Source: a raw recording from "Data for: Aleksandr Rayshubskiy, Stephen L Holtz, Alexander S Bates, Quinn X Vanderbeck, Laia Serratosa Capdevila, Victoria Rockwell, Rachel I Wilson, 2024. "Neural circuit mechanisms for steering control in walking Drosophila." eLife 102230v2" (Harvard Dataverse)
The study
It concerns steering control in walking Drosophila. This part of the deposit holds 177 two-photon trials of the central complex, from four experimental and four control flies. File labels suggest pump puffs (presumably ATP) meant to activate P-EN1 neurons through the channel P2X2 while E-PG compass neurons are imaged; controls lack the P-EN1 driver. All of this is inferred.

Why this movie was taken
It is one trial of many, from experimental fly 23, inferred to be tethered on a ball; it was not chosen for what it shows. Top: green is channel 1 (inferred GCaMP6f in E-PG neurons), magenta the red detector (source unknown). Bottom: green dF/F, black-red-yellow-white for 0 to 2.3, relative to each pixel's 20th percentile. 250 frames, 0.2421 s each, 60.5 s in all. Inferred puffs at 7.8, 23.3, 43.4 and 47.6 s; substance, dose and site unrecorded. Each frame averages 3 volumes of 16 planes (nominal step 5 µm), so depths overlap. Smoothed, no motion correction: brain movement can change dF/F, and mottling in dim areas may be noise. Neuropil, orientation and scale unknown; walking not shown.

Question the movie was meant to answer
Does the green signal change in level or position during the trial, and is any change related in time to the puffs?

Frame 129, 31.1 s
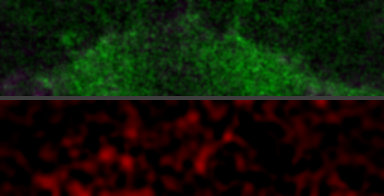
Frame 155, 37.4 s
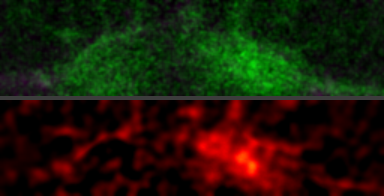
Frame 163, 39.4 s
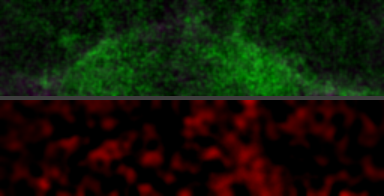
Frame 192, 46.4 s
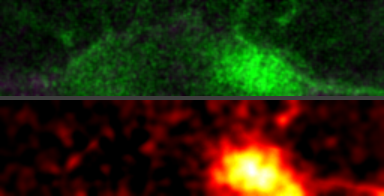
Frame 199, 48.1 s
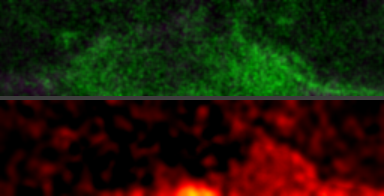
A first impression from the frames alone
Territory outline looks more convex, with a bright arc and a dark cleft, after each of the last three puffs. Seen: at 24.1, 44.7, 48.4 and 50.1 s the raw outline on this side looks rounded outward, with a thin bright arc separated from the neuropil by a darker line; at 22.4, 46.7 and 51.8 s the border slopes straight. The notes read the arc as an active neurite. Inference: a puff-linked depth change or local swelling could instead bring another plane into view, and the same shift might contribute to the lower-edge signal. This is the most important alternative to a pure firing response. An active neurite making the border look fuller remains equally possible.

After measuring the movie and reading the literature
Bright edge arc is probably a lit-up fibre
The fly's compass region seems to bulge after a puff, but we could not measure a bulge: a thin strand already there brightened at 7 of 8 puffs in one fly, the same 7 that sent activity strongly to the far edge, so it is probably an active nerve fibre.

One test could not be run. Showing that the arc is a fibre of the cells active at the lower edge needs the 16 planes singly, and the film merges them. Merging and smoothing could also let a small depth change alter the arc's brightness. So the mechanism below is inferred.

E-PG neurons are the fly's compass cells: each fills one wedge of the ellipsoid body and sends a fibre to the protocerebral bridge and gall. ATP puffed into the bridge makes their activity bump jump, usually to the same place. The first reader saw a rounder outline, a bright arc and a dark cleft after the last three puffs.

The arc is real: it brightens 1.5-1.9 fold at 3 of 4 puffs. The bulge is not confirmed. The outer half-maximum changes by -0.5, +0.5 and -1.5 px, and arc and cleft are already measurable in quiet epochs. The lobe dims as the bump leaves and the thin line lights up, so the edge looks curved.

The arc goes with one destination of the bump. Across two movies of fly 23 it brightens at 7 of 8 puffs, the 7 at which the lower edge rises 1.9-2.9 fold; at the eighth the bump passed through the upper middle and the arc stayed flat. Removing motion and landmark changes leaves a correlation of 0.67 and 0.86. This is one fly.

Several results are weaker or adverse. Off-puff coupling in the main movie is 0.19, and its single off-puff lower-edge peak had no arc rise. Arc gain is not proportional to lower-edge gain. At puff 2 landmarks shifted by up to 1.8 px and the right-hand match dropped, although such a shift would dim the arc. In control fly 02, without the P-EN1 driver, a mirror-side arc moves with its lower-edge signal at 6 of 7 puffs and without puff-locking (2 up, 1 flat, 4 down), but the correlation falls from 0.74 to 0.33 once landmark changes are removed. Those landmarks include fibres, so this may over-correct; I no longer treat that fly as decisive. Regions were drawn after seeing the maps.

The best account is an active process at the border (about 86%), probably the fibre bundle of the wedge at the lower edge (about 75%). A depth change is left at about 8%.

The source paper reports the jump; the passages read do not mention the arc, and its figures could not be seen. Turner-Evans 2017 already imaged E-PG processes outside the ring. What is left as new is a small description, useful mainly as a caution that an apparent outline change need not mean motion.

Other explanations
1. A different E-PG bundle co-active with, but not continuous with, the lower wedge (about 11%). For: continuity not traced, gains not proportional. Against: nothing direct.
2. Puff-linked depth or shape change showing another plane (about 8%). For: merged planes, no usable static channel; at puff 2 landmark match fell 0.93 to 0.85 and moved up to 1.8 px; in control fly 02 motion alone explains 42% and motion plus landmark components 77% of arc variance. Against: in fly 23 the same regressors explain only 27% (main) and 11% (trial 06), coupling survives their removal, landmark match is steady at puffs 3 and 4 (within 0.02), and puff 1 gives no arc.
3. Local swelling or push by the injection (about 3%). For: timing. Against: no outward move of the outer half-maximum in 2 of 3 puffs and +0.5 px in the third; Methods put the pipette in the protocerebral bridge; control fly 02 puffs give arc up 2, flat 1, down 4 of 7.
4. Rigid movement (about 2%). For: shifts of up to 1.8 px. Against: simulated shifts reach at most +16% (main) or +23% (trial 06), against +46 to +117% observed; clear movement spells shift the image 2-4 px and light edge lines on both sides.
5. Dye or background leak (about 1%). For: background rises from about 5 to 6.5 units, Alexa594 in pipette. Against: gain is a thin line; partial r 0.66 with background removed.

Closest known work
Nearest: PMC5440168, Turner-Evans 2017 (passages opened): E-PG cells have spiny ellipsoid-body arbors and projections to bridge and gall, and E-PG processes in the gall were imaged while P-ENs were activated. Same: E-PG processes outside the ring are imaged as responding. Different: gall, not a border fibre tied to one bump position. LEFT AS NEW: only the description of a border arc that brightens at one bump position.
PMC12279373 (passages opened): same data set, bump jumps to a repeatable place; arc not mentioned. PMC9477501, Hulse 2021 (passages opened): each EPG links one EB wedge, one bridge glomerulus and the gall; anatomy only. PMC6283239, Wolff 2018 (passages opened): columnar-cell catalogue, anatomy only. PMC7318612 (not opened, abstract opening only): z-motion artefacts in mouse imaging, the rival mechanism. No paper describing this arc was found in ten searches.

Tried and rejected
Rigid motion: landmark tracking with an imposed-shift control, simulated shifts, per-frame motion and landmark-component regression. Outward bulge: half-maximum profiles. Drift or bleaching: detrending and circular-shift null. Trial 24 and control fly 03 as negative controls: bottom signal never rises, uninformative. Control fly 02 as a decisive test: withdrawn, because its coupling falls to r 0.33 after landmark components are removed. High-versus-low-arc profile: the peak finder picks the lobe in low-arc frames, so not usable. Magenta channel as static marker: not used; its movie-wide trace also varies. Not runnable: single planes. Ten searches used; Green 2019 and Wolff 2015 not returned, so not read.

